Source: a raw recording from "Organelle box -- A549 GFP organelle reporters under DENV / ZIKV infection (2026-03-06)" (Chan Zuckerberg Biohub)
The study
Live A549 human lung adenocarcinoma cells, each well carrying one GFP organelle marker, were imaged in 3D every 6 h on a spinning-disk confocal: dengue-infected, Zika-infected, or uninfected (two wells).

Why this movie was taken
It is one of 9 fields from Zika well D3 with this marker, in a collection comparing organelles across conditions; dengue (C3) and uninfected (A3, B3) wells were filmed with the same layout and fixed contrast. It was not chosen for what it shows. Left: GFP-tagged VPS35, a marker for retromer/endosomes, as a maximum projection that may not span the cells' whole depth, gamma 0.7; the brightest parts can saturate. Right: label-free phase of the same field, one plane, reconstructed from brightfield. 0.353 µm per pixel; fluorescence is reduced in size. Only 4 frames, at 0, 6, 12 and 18 h after the first; filming began a few hours after virus was added, exact delay and dose not given. No channel reports which cells are infected. Cells can move, divide or detach unseen between frames. Bleaching, drift and focus are uncorrected. Fields of one well may overlap and are not independent replicates.

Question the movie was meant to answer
In a well given Zika virus, do the VPS35-GFP signal and the cells' appearance in phase change over 18 h, and if so how?

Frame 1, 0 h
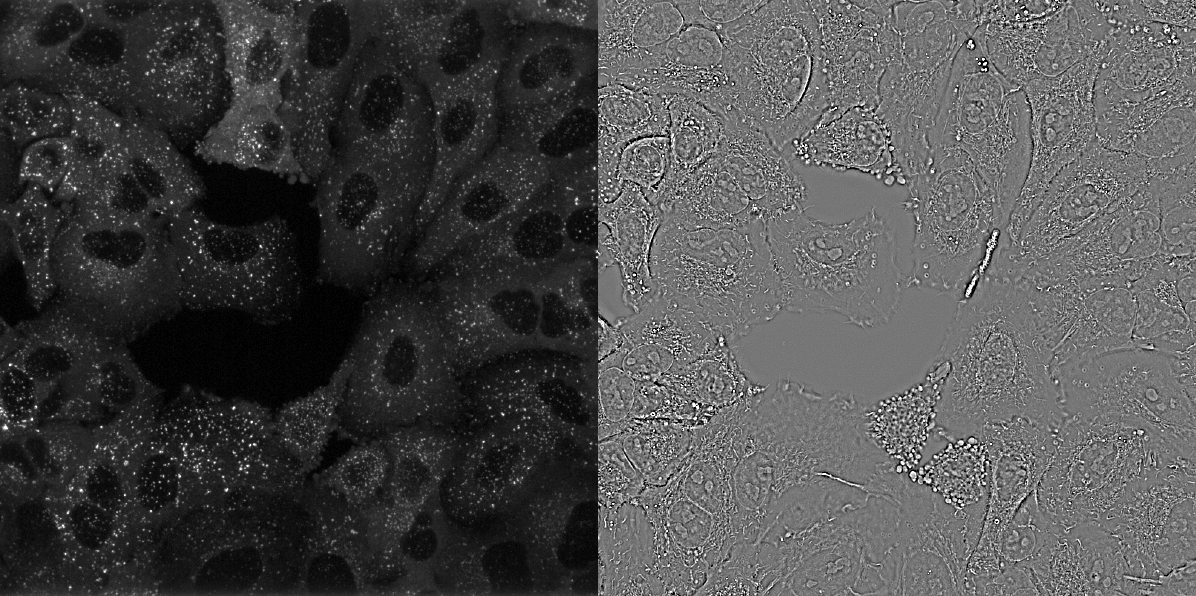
These A549 lung carcinoma cells are sorting endosomal cargo with retromer, whose VPS35 subunit carries the GFP. Retromer cycles between cytosol and endosomal membrane, where it is known to gather receptors and transporters into tubules bound for the Golgi or plasma membrane, sparing them from lysosomal breakdown. Both pools show here: a dim cytosolic haze that leaves nuclei dark, and many discrete puncta, probably endosomes, scattered through the cytoplasm and denser beside some nuclei. The few spots over nuclei probably lie above or below them, flattened in by the projection.

Zika enters through endosomes and, in other work, replicates on remodelled ER, so infection could shift retromer's recruitment or the endosomes' position. The experiment asks whether that happens over the next 18 h.

Most cells are spread and joined in a nearly continuous sheet around a branched cell-free gap, with intact nuclei and nucleoli in phase. A few look stressed: a cell at the gap's upper edge has a blebbed margin and puncta gathered beside its nucleus, two below the gap are packed with coarse, refractile granules, and several at the left margin are compact. The blebbed cell's bright cytosolic pool is not itself a stress sign, because the spread, unblebbed cell behind it is as bright; both may simply express more tagged VPS35. Early infection, ordinary culture death or handling could explain the stressed cells. With no pre-virus frame or infection reporter, this is a starting point, not an uninfected baseline.

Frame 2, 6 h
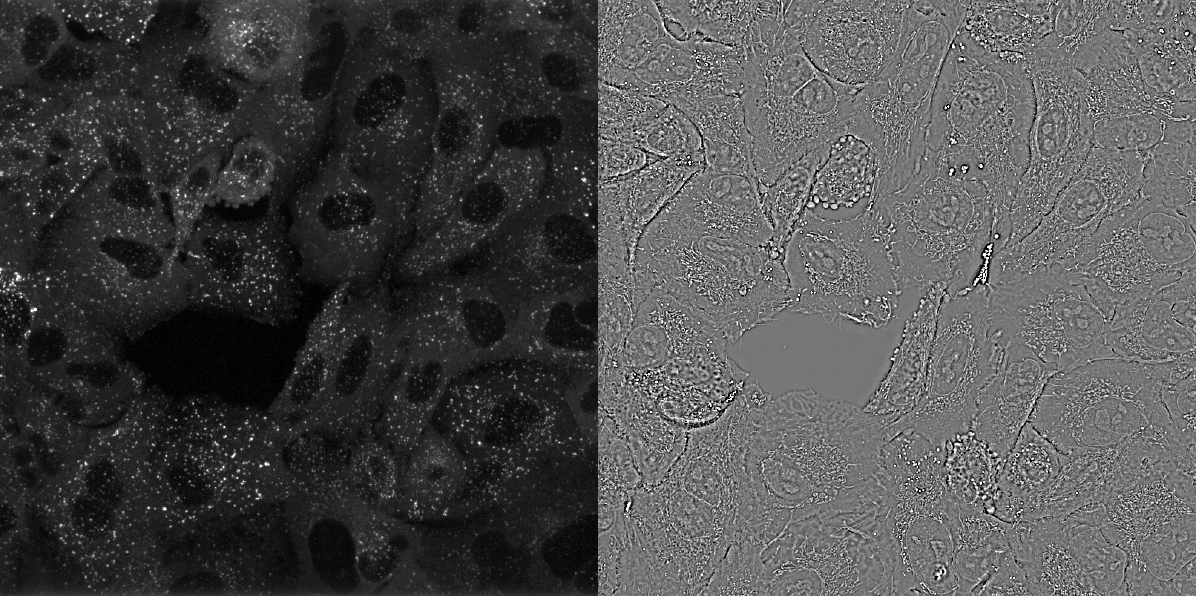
Retromer stays on scattered endosomes in most cells: VPS35 puncta remain discrete over a dim cytosolic pool, at nearly the same density as before (about 60 per 1,000 µm² of cell), with no sheet-wide clustering or dispersal. Any early effect of Zika on its recruitment is therefore too small, or confined to too few cells, to stand out here.

The larger change is in the sheet itself. Cells have moved into the gap, shrinking it from about 2,800 to 1,300 µm²: its upper lobe is nearly filled, its right-hand channel narrowed, and a smaller gap at the left margin has closed. This is probably the spreading and crawling A549 cells normally do at a free edge, and suggests that most are still healthy.

What is probably the blebbed cell has drawn in by about a third to a compact, granule-filled body, still blebbing toward the gap. Its cytosolic VPS35 stays about 2.5 times the field's level without rising, so contraction does not account for its brightness; higher expression is likelier. A thin, spindle-shaped cell now lies against it, either newly arrived or a product of a division not seen.

Of the two granule-packed cells, one persists. The other's place now borders an elongated cell still edged with granules, so it probably re-spread. Next to the persistent one, a smaller cell with finer granules and a brighter cytosol has appeared, where a spread cell sat before. Infection, stress or ordinary turnover all remain possible.

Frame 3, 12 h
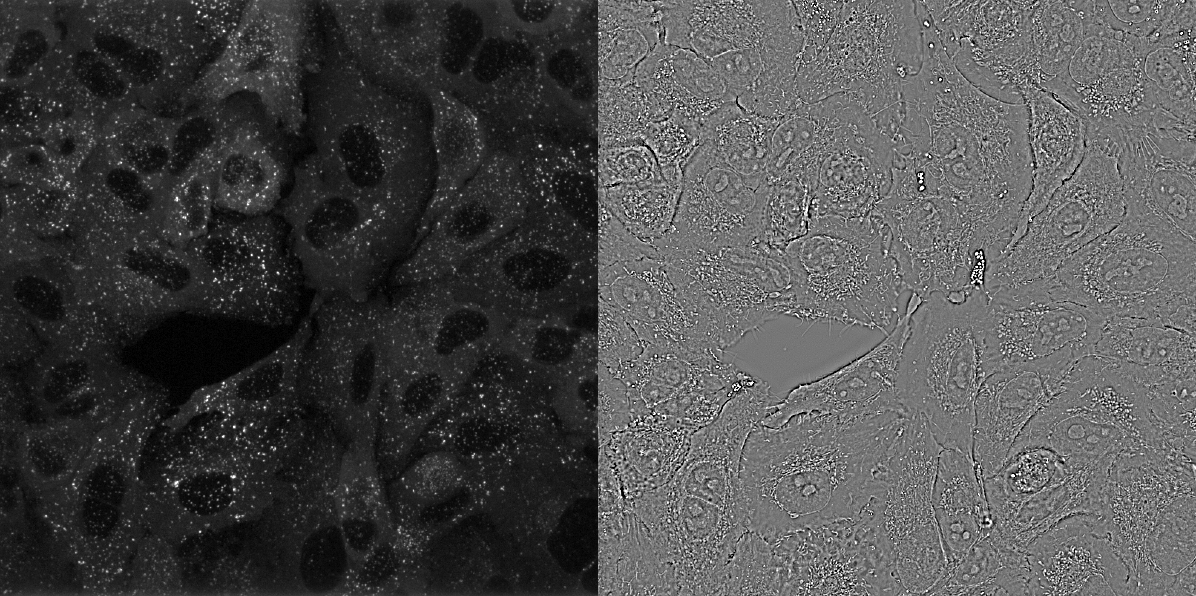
The probable blebbed cell above the gap seems to have recovered rather than died. What is most likely the same cell now has a smoother margin, a visible nucleus in phase and far fewer refractile granules, so its blebbing was probably reversible cortical contraction, not committed apoptosis. Its cytosolic VPS35 is as bright as before, which again suggests expression rather than shape, and its puncta are discrete and spread around the nucleus, so retromer is still on endosomes.

Cells keep closing the free edge. One, probably the elongated cell at the gap's right side, now stretches along its lower border, the channel beside it is nearly closed, and the main opening has lost about 40% of its area, to roughly 750 µm².

The coarse-granuled cell below the gap is no longer recognisable; a flatter cell with a clear nucleus occupies its place, so it may have re-spread or been replaced. The granule-filled body now seen there is more likely its finer-granuled neighbour, which has kept its position and rounded further, with dense fine VPS35 puncta. In the upper right, a cell that was spread at 6 h has pulled in to a tapered shape with puncta along its margin, so contraction is starting in new places as it eases in others.

Across the sheet, VPS35 shows no shared redistribution, and phase shows no spreading cell damage. Zika may still be acting in ways neither channel reveals.

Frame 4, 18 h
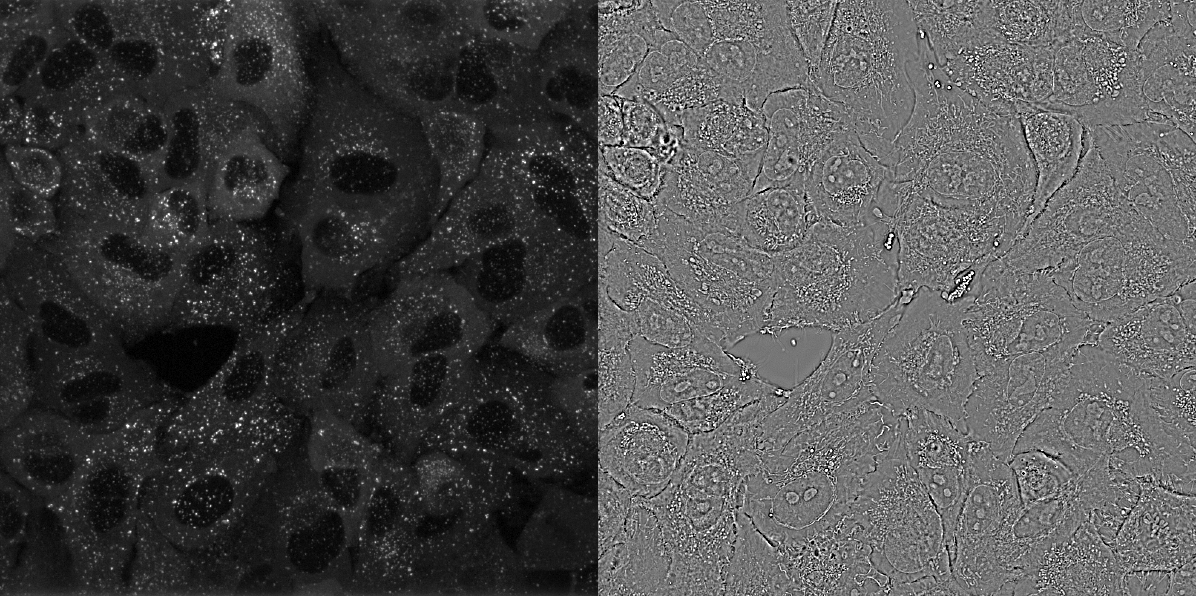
At least one cell is dividing: in the lower right corner, a cell's nucleus has given way to short, thick rods in an oblique band, almost certainly condensed chromosomes near metaphase. VPS35 haze now fills most of the former nuclear space, as expected once the nuclear envelope breaks down, and few puncta are visible. Some cells in this well are therefore still cycling.

The sheet keeps closing its gap, now mainly from the right, to about 330 µm². The cell stretched along the lower border has shortened and broadened, and neighbouring cells fill the former channel end.

Retromer remains on discrete endosomes, and puncta are no more concentrated near nuclei across the field than at 0 h. In the previously blebbed cell, still bright but smooth-edged, puncta again sit at one side of the nucleus, as they did at 0 h, and its left-hand neighbour now gathers its own. Dynein-driven transport inward or a change in cell shape could do this; it is not a clear Zika effect.

At the left margin, where compact cells have been present throughout, refractile material now lies beside the cluster, suggesting local stress or death. The granular body at lower right stays compact, its VPS35 still a dense fine cluster, and the tapered cell at upper right has drawn in further.

Over 18 h, this field shows neither sheet-wide retromer redistribution nor widespread cell damage. Without an infection reporter, that cannot establish that Zika has no effect.

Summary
Retromer cycles between cytosol and endosomal membrane, where it is known to sort receptors and transporters away from lysosomal breakdown. VPS35-GFP shows both pools throughout: a dim cytosolic haze and discrete puncta, probably endosomes, scattered in most cells.

The sheet changed more than the organelle. At 0 h the cells bordered a large, branched gap, and one cell at its upper edge was blebbing. The gap shrank steadily, from about 2,800 µm² to 1,300, 750 and 330 µm² in successive frames, probably by ordinary spreading and crawling. The blebbed cell, if correctly followed, contracted by 6 h and had re-spread with a clear nucleus by 12 h. Other cells went the opposite way: one below the gap became compact and granular by 6 h and stayed so, and one at upper right drew in between 6 and 18 h. A left-margin cluster was compact throughout and bordered by refractile material at 18 h. A cell near metaphase at 18 h shows that division continues. Most cells stayed flat, joined and nucleated.

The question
Partly answered. In this field, VPS35 puncta stay discrete and mostly scattered, with stable density (61, 59, 56 and 57 per 1,000 µm² of cell), stable share of the signal (about 24%) and unchanged spread around nuclei. These field averages would miss a change in a few cells. In phase, the main change is gap closure; stress is local, easing in some cells and appearing in others. Three fields from the uninfected wells also show gaps being narrowed or closed and granular cells, and one granule-packed cell there gives way to flatter cells by 6 h, so neither needs Zika. Puncta held a larger share of the signal in the two uninfected fields measured (about 30–32%) than in three Zika-well fields (23–27%), but already at the first frame and without a trend; expression, cell density or early infection could explain it. Infected cells are unmarked and there is no pre-virus frame. The window may also be short: in other work over 80% of infected HeLa cells had gathered their ER into a perinuclear Zika replication compartment by 32 h [PMC10754076], and infected A549 layers had lost their electrical impedance by 76 h at the doses tested [PMC9431523].

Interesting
1. The blebbed cell seems to recover between 6 and 12 h, losing most refractile granules. This could be reversible cortical contraction, or recovery from stress. Moderately sure, because identity was inferred across 6 h gaps, though its unusually bright cytosol helps. Vaccinia-infected HeLa cells also bleb and then re-spread [PMC5425256], but nothing here ties this to Zika. Test: image every few minutes with caspase and membrane-integrity reporters.

2. Neighbouring cells differ strongly in VPS35: some below the gap carry many bright puncta at 0 and 6 h beside dim cells, and the blebbed cell keeps a cytosolic pool about 2.5 times the field's level whether contracted or spread, which points to tag expression. Endosome size, thickness or infection could add to the puncta differences. Sure of the difference, not its cause. Test: segment puncta in 3D, normalise to total GFP per cell, then stain for viral envelope protein and EEA1.

3. Puncta sit beside the nucleus in the recovered cell at 0 h, surround it at 12 h and return to one side at 18 h, when its left neighbour's gather too. Dynein-driven transport or shape change could explain it; low confidence in any viral link. Test: measure radial puncta distribution against cell area in infected and uninfected wells, with and without dynein inhibition.

